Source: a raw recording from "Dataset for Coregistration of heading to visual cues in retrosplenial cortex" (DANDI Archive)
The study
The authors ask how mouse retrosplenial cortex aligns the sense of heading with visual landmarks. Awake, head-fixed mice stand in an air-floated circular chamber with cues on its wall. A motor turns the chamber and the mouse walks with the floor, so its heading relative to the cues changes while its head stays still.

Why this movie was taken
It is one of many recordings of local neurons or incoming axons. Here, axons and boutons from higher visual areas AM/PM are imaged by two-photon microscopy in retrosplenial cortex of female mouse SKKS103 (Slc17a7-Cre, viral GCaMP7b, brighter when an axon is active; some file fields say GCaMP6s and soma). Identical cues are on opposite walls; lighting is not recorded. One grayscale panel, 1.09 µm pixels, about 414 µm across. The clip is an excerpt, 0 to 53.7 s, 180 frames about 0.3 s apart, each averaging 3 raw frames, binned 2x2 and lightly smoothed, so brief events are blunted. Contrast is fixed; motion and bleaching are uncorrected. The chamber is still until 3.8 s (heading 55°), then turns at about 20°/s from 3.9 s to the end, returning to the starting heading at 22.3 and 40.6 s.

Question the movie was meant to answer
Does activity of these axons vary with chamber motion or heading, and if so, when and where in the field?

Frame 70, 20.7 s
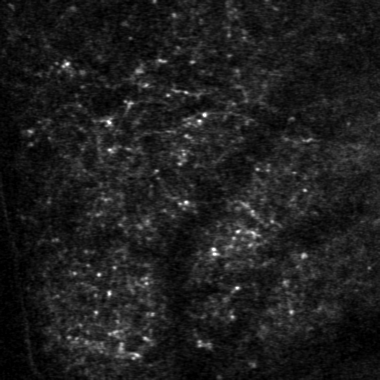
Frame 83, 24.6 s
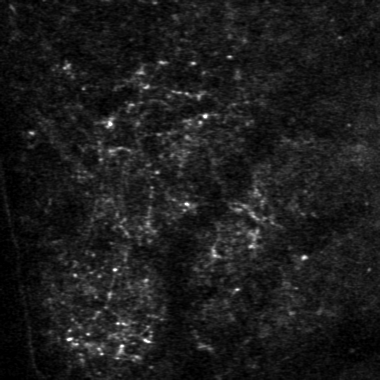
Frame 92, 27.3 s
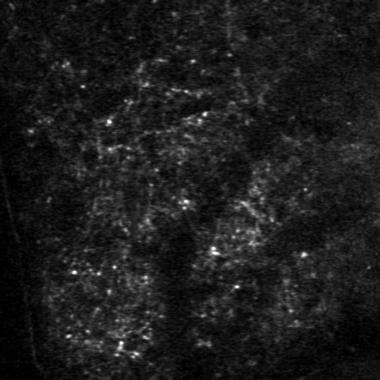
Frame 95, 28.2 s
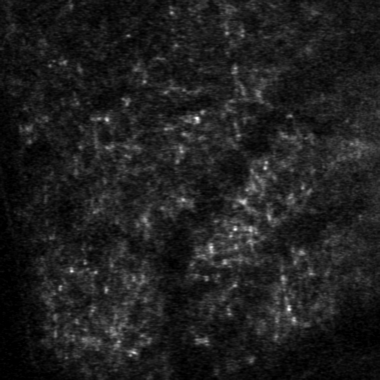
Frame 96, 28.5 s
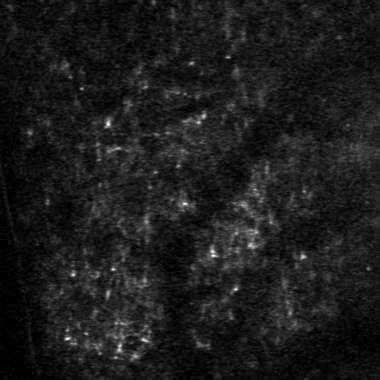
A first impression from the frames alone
A two-event firing sequence in one axon group repeats with the same spacing one lap later. Seen in frames: the band rises at 18.0 and 22.2 s, then again at 36.0 and 40.2 s. The 4.2 s spacing (about 80° of turn) is kept, and each partner returns 18.0 s later, close to the 18.3 s lap. The 22.2, 36.0 and 40.2 s events rise abruptly while surroundings stay level and decay over seconds, so calcium is likelier than refocusing; the 18.0 s flare is weak. Against simple heading tuning, the band fired at rest at 3.3 s, and its rises near 9.6 and 30.0 s are about 20° to 40° apart in heading. Inference: the group may carry a multi-peaked heading or cue-position signal, a saccade or stepping sequence repeated each lap, or irregular bouts that matched by chance. Two repeats cannot decide.

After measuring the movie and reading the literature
Irregular flashes of one neurite, not a repeating sequence
A branched nerve fibre in the mouse's navigation cortex really does flash at the times reported, but these are 4 of about 13 flashes, and the full set does not repeat from one chamber turn to the next more than chance allows, although under three turns is too little to exclude weak repetition.

Three tests could not be run: whether events occur at 54 and 58 s, just past the excerpt; whether more laps show alignment; and whether events follow eye or leg movements. The conclusion is limited to one neurite in one clip.

The first reader saw a band of labelled processes in retrosplenial cortex brighten at 18.0 and 22.2 s and again at 36.0 and 40.2 s, one lap later. All four brightenings are real. A region defined only from an event at rest rises at each, more than any of 400 displaced regions, while its surround stays level and motion is not raised. The 18.0 s event is weak, as the reader said. Averaging three raw frames and binning blunt the events and round intervals to 0.3 s, but would not create transients confined to one branched shape. Excerpting matters more: fewer than three laps make chance matches easy.

Correlating pixels with the band reveals a second strand 181 µm away with the same time course (0.86). The simplest inference is two branches of one neuron, though this is untested, as is whether it is an incoming axon or a local dendrite.

The summed trace has 13 onsets during rotation, 10 of them visible in both stretches separately. They include clear ones at 42.6, 46.2 and 50.4 s that the reader did not list. A 4.2 s gap occurs four times; only two of these gaps are a lap apart. Of eight events early enough to have a partner a lap later, three do. Lap pairs, repeated doublets and clustering by heading do not exceed random times or shuffled intervals (p 0.13 to 0.42). Lap-to-lap correlation is 0.08. Some earlier or trimmed event lists gave nominal p values of 0.035 to 0.065, which did not hold across null models.

This excludes only reliable repetition. In simulations the pair test detects 76% of sequences that are 80% reliable per lap, but 40% of those that are 60% reliable. The trace measure does find lap repetition in one of three other-mouse recordings opened (16005593).

A weak regularity near 2.02 s remains (p=0.013). It was found after looking and changes with the event list and null model.

The source paper reports visual axons as bimodal in light and untuned in darkness and merges correlated ROIs; lighting here is unrecorded. A neurite firing without lap locking is therefore ordinary. I judge firing unrelated to heading, with chance lap matches, about 70% likely.

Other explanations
(1) Heading or cue-position signal, multi-peaked or unreliable. For: 18.0 to 36.0, 22.2 to 40.2 and 11.7 to 30.0 s match a lap; low power for unreliable tuning. Against: unmatched strong events, activity at rest, lap correlation 0.08, all heading tests p>=0.13 on the final list. About 15%.
(2) Behavioural rhythm (stepping, refixation saccades) on a roughly 2 s grid, about 40° of turn. For: best period 2.02 s, p=0.013 by block permutation; 0 of 141 other regions as regular. Against: interval shuffle p=0.14-0.31; first half prefers 4.2 s; depends on the event list; no behaviour record. About 12%.
(3) Focus, motion or processing artefact. For: brain moves near 5, 7.5 and 28 s, and the 28.8 s onset, which follows one, is absent from the band. Against: flat surround, no extra motion at events, selective to one branched shape. About 3%.
Separate identity question, compatible with any of these: a local retrosplenial dendrite from virus spread rather than an AM/PM axon. For: continuous forked processes, distant co-active stretches. Against: width mostly 4-6 px like boutons, varicose parts, no soma seen. About 25%, undecided.

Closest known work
Nearest: PMC10082791 (source, opened). Same recordings; visual axons bimodal in light, untuned in darkness, co-active ROIs merged as one axon. What is left: only the event times of one neurite in one clip, which show no established new property.
PMC7064342 (opened, axon passages): V1 boutons in retrosplenial cortex with landmark-anchored fields, correlated boutons collapsed to one axon; differs in source area and task.
PMC6974354 (opened, tuft passages): tuft branches of one layer 5 cell share transients, r=0.92; similar if these are dendrites; V1, not retrosplenial.
PMC7438634 (abstract only): visual-position and locomotion activity in retrosplenial somata.
PMC6664352 (abstract only): review of calcium signals in somata, axons and dendrites.

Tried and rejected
Lap, half-lap and heading alignment: no excess on the final list. An earlier event list gave repeated doublets p=0.036 (7 events) and 0.065 (11) against uniform times, 0.33 and 0.27 against interval shuffle, and one nominal p=0.035 for 180° clustering under interval shuffle (uniform 0.50) among many tests; dropping 8.4 and 28.8 s from the final list gives doublets p=0.052 and 0.25. The excess of 4.2 s intervals (p<0.0005 uniform) was noticed first, so is not a fair test, and an interval shuffle cannot address it. The 2 s grid gives p=0.001 uniform for 11 events but 0.067 for 13. Shared timing with other regions: only 14 onsets qualified, too few. Neurite in the same-mouse movie: not recovered, inconclusive. Axon versus dendrite by width: not decisive.

